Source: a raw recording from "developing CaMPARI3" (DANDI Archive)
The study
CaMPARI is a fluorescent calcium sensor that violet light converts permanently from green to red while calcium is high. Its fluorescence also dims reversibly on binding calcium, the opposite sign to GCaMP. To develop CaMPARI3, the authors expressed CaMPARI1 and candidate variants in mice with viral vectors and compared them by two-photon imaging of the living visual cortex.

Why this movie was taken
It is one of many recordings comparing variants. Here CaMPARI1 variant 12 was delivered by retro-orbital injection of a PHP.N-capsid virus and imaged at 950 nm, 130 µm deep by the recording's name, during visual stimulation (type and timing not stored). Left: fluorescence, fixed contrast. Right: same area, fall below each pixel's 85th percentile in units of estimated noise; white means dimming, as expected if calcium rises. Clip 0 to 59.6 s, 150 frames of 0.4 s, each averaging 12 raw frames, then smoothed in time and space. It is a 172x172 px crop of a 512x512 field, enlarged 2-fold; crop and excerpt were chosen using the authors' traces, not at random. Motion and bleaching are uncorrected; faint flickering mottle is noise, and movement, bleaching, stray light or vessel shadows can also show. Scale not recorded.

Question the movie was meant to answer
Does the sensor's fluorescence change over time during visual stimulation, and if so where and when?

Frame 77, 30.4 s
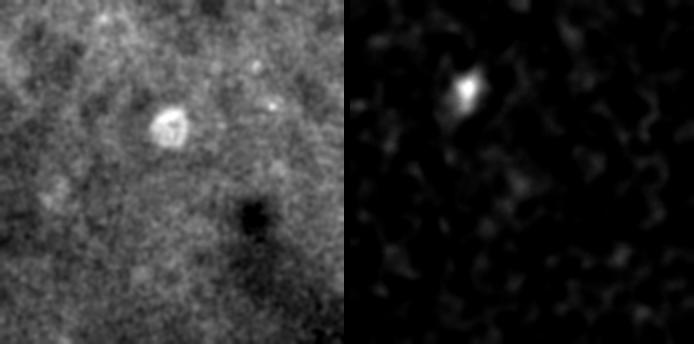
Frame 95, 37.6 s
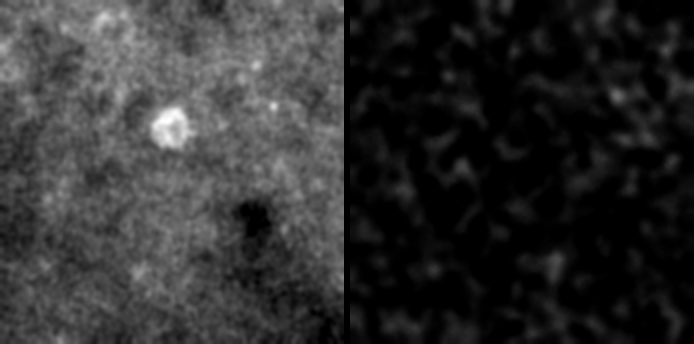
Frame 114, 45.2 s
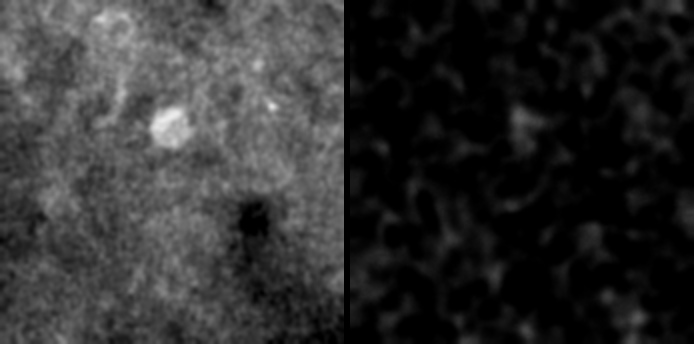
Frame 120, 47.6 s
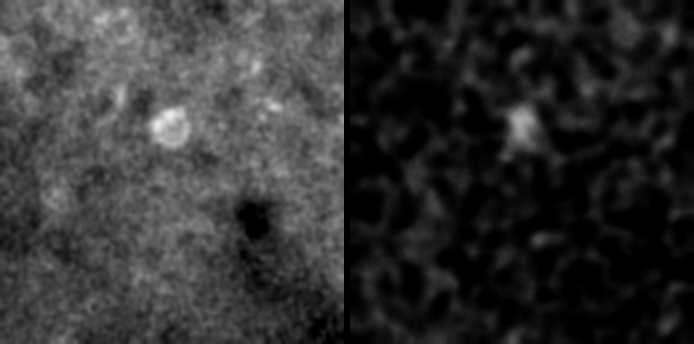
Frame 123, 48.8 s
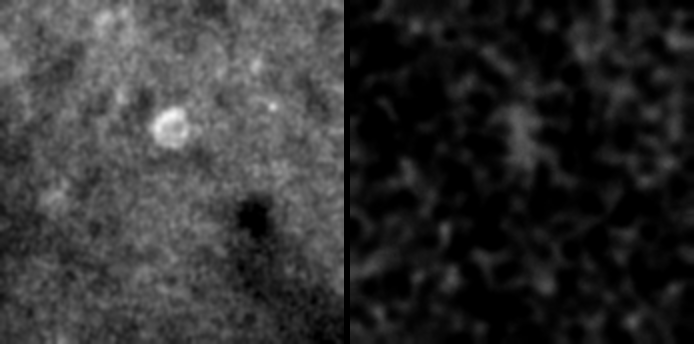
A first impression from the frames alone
The same dim structure reversibly dims twice, while the brighter cell next to it has no matching large event. Seen: strong, compact dimming at 30.4 and 32.0 s that is gone by 34.0 s, then again from 56.0 s, strongest near 57.2 s and nearly gone by 59.6 s. Both events are centred on the streak. Known: CaMPARI dims reversibly when it binds calcium. Inference: two calcium rises in one dim neuron or a large process. This is the best evidence in the clip that variant 12 reports activity by dimming. The most responsive element is not the brightest cell, so choosing cells by brightness could miss responders. The tissue is less stable during the second event, so that one is less secure.

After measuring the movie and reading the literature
A dim brain-cell structure twice darkens
In one mouse visual-cortex recording, one small dim structure darkened by about a tenth for roughly four seconds and recovered, and less securely darkened again 27 seconds later, as expected if calcium rose there; this behaviour of the sensor has been published before.

Limits first. The calcium cause could not be tested: there are no stimulus times, no calcium-insensitive channel and no z-stack. What follows rests on one structure and two events in one clip.

CaMPARI loses green fluorescence when it binds calcium, so an active cell should darken and recover. The upper part of a dim curved streak beside the brightest cell does this. Measured in the left panel after registration and ring subtraction, it fell about 11% at 30.4 s and was back by 34 s, then fell about 8% at 57.6 s, with two thirds of the recovery seen before the clip ends. These are the two deepest local dips of the clip, in the same place (footprint correlation 0.79). Averaging and smoothing act over 0.4 s and cannot make a 4 s dip, but the excerpt was chosen to contain one.

Movement is the main rival. In event 1 sharpness, position and distant brightness are steady, and after regressing nuisance signals at every location the site stands at -31.6 against -10.0 elsewhere. Event 2 survives less well: -18.7 against -16.1, with a 1% global fall and slightly lower sharpness. Against my reading, two much fainter structures of 39 lost a larger share of their contrast in event 1, near noise level. I give calcium 88% for event 1 and 70% for event 2.

The bright cell is flat in event 1 (+0.2%), but falls by about 4% near 33 s and 47 s and by 3% in event 2, so 'no matching large event' holds and 'inactive' would not. The warning against choosing cells by brightness is one example: in other movies, responders are the brightest elements in two of four.

The lower tail of the streak is bright enough to test and does not dim. It may be a separate fibre; whether the responder is a dendrite or the edge of a soma is unresolved.

Local dips occur in four of five other movies, each also cropped around one, so this is no frequency. The 26.9 s interval fits no simple 8 or 12 s cycle.

No CaMPARI3 paper was found. The nearest opened paper, PMC9871923, reports reversible dimming of CaMPARI1 neurons in mouse V1 during 4 s gratings, median peak -0.105. Sign, size and duration agree. What remains is one more example, in variant 12 delivered through the blood: real, but ordinary.

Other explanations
1. Axial movement. Event 1 about 6%: sharpness, position and distant brightness do not change, and the tail and bright cell stay, but 2 faint structures also fade, and there is no z-stack. Event 2 about 22%: lower sharpness, 1% global fall, x drift to 0.3 px; against it, no other of the 40 structures loses as much contrast (streak -67%, next -42%), and six quiet frames with similar x shift show no dip.
2. Noise or selection. Event 1 under 1%; event 2 about 3%. Selection does inflate apparent frequency.
3. Processing. Twelve-frame averaging and 0.4 s smoothing cannot create a 4 s dip, and the right panel's percentile baseline is not used: the dip is measured in the left panel. About 1%. Excerpting does determine that a dip is present and truncates event 2.
4. Bleaching or stray light. About 1%: event 1 is local and recovers.
5. Vessel dilation or shadow. About 2%: no vessel seen at the site, footprint matches the label.
6. pH, metabolic or glial change. About 3%; not excluded.
7. 'Choosing cells by brightness misses responders': 1 example here; among 4 other movies with dips, responders are the brightest elements in 2 and not in 2. Not supported as a general statement.

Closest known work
NEAREST: PMC9871923 (passages opened). SAME: reversible CaMPARI1 dimming in some mouse V1 neurons during gratings; 950 nm, 512x512, 30 frames/s; the Fig. 4 caption describes example traces and a median peak response of -0.105. Its 8 directions x 5 repeats with 4 s on and 4 s grey would last about 320 s, close to 9640 frames (shared protocol is inference). DIFFERENT: local injection, cell bodies, no variant 12. LEFT AS NEW: one example in variant 12 by systemic virus, in a small structure beside a flat bright cell.
PMC6202339 (passages opened): SAME calcium-dependent fluorescence of V1 neurons; DIFFERENT CaMPARI2, cells.
PMC10570384 (passages opened): SAME mentions dynamic CaMPARI recording, PHP.N vector; DIFFERENT local injection, photoconversion readout.
PMC6974354 (passages opened): SAME calcium events in V1 dendrites, branch-specific ones rare; DIFFERENT GCaMP6, layer 5.
PMC9899252 (passages opened): SAME retro-orbital sensors in V1; DIFFERENT GCaMP family.
Fosque et al. 2015, the original CaMPARI paper: not opened.

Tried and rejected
Stimulus locking: distant tissue shows only weak spectral peaks (7.5, 20, 8.6 s); half-onsets 26.9 s apart are 3.36 cycles of 8 s or 2.24 of 12 s. Not shown.
Motion regression on the streak trace: explains 25% of quiet-time variance; leaves event 1 at -34 and cuts event 2 to -16 (residual SD 4.0).
Nuisance regression at every location: event 1 stands far out, event 2 only just.
Tail: my first report called it too dim to test. A check shows it is testable and does not dim.
Other small structures: the streak has the largest absolute loss in both events but not the largest fractional loss in event 1.
Coupling to the bright cell: quiet-time correlation 0.18.
Search for bright, poorly responsive neurons: nothing directly usable.

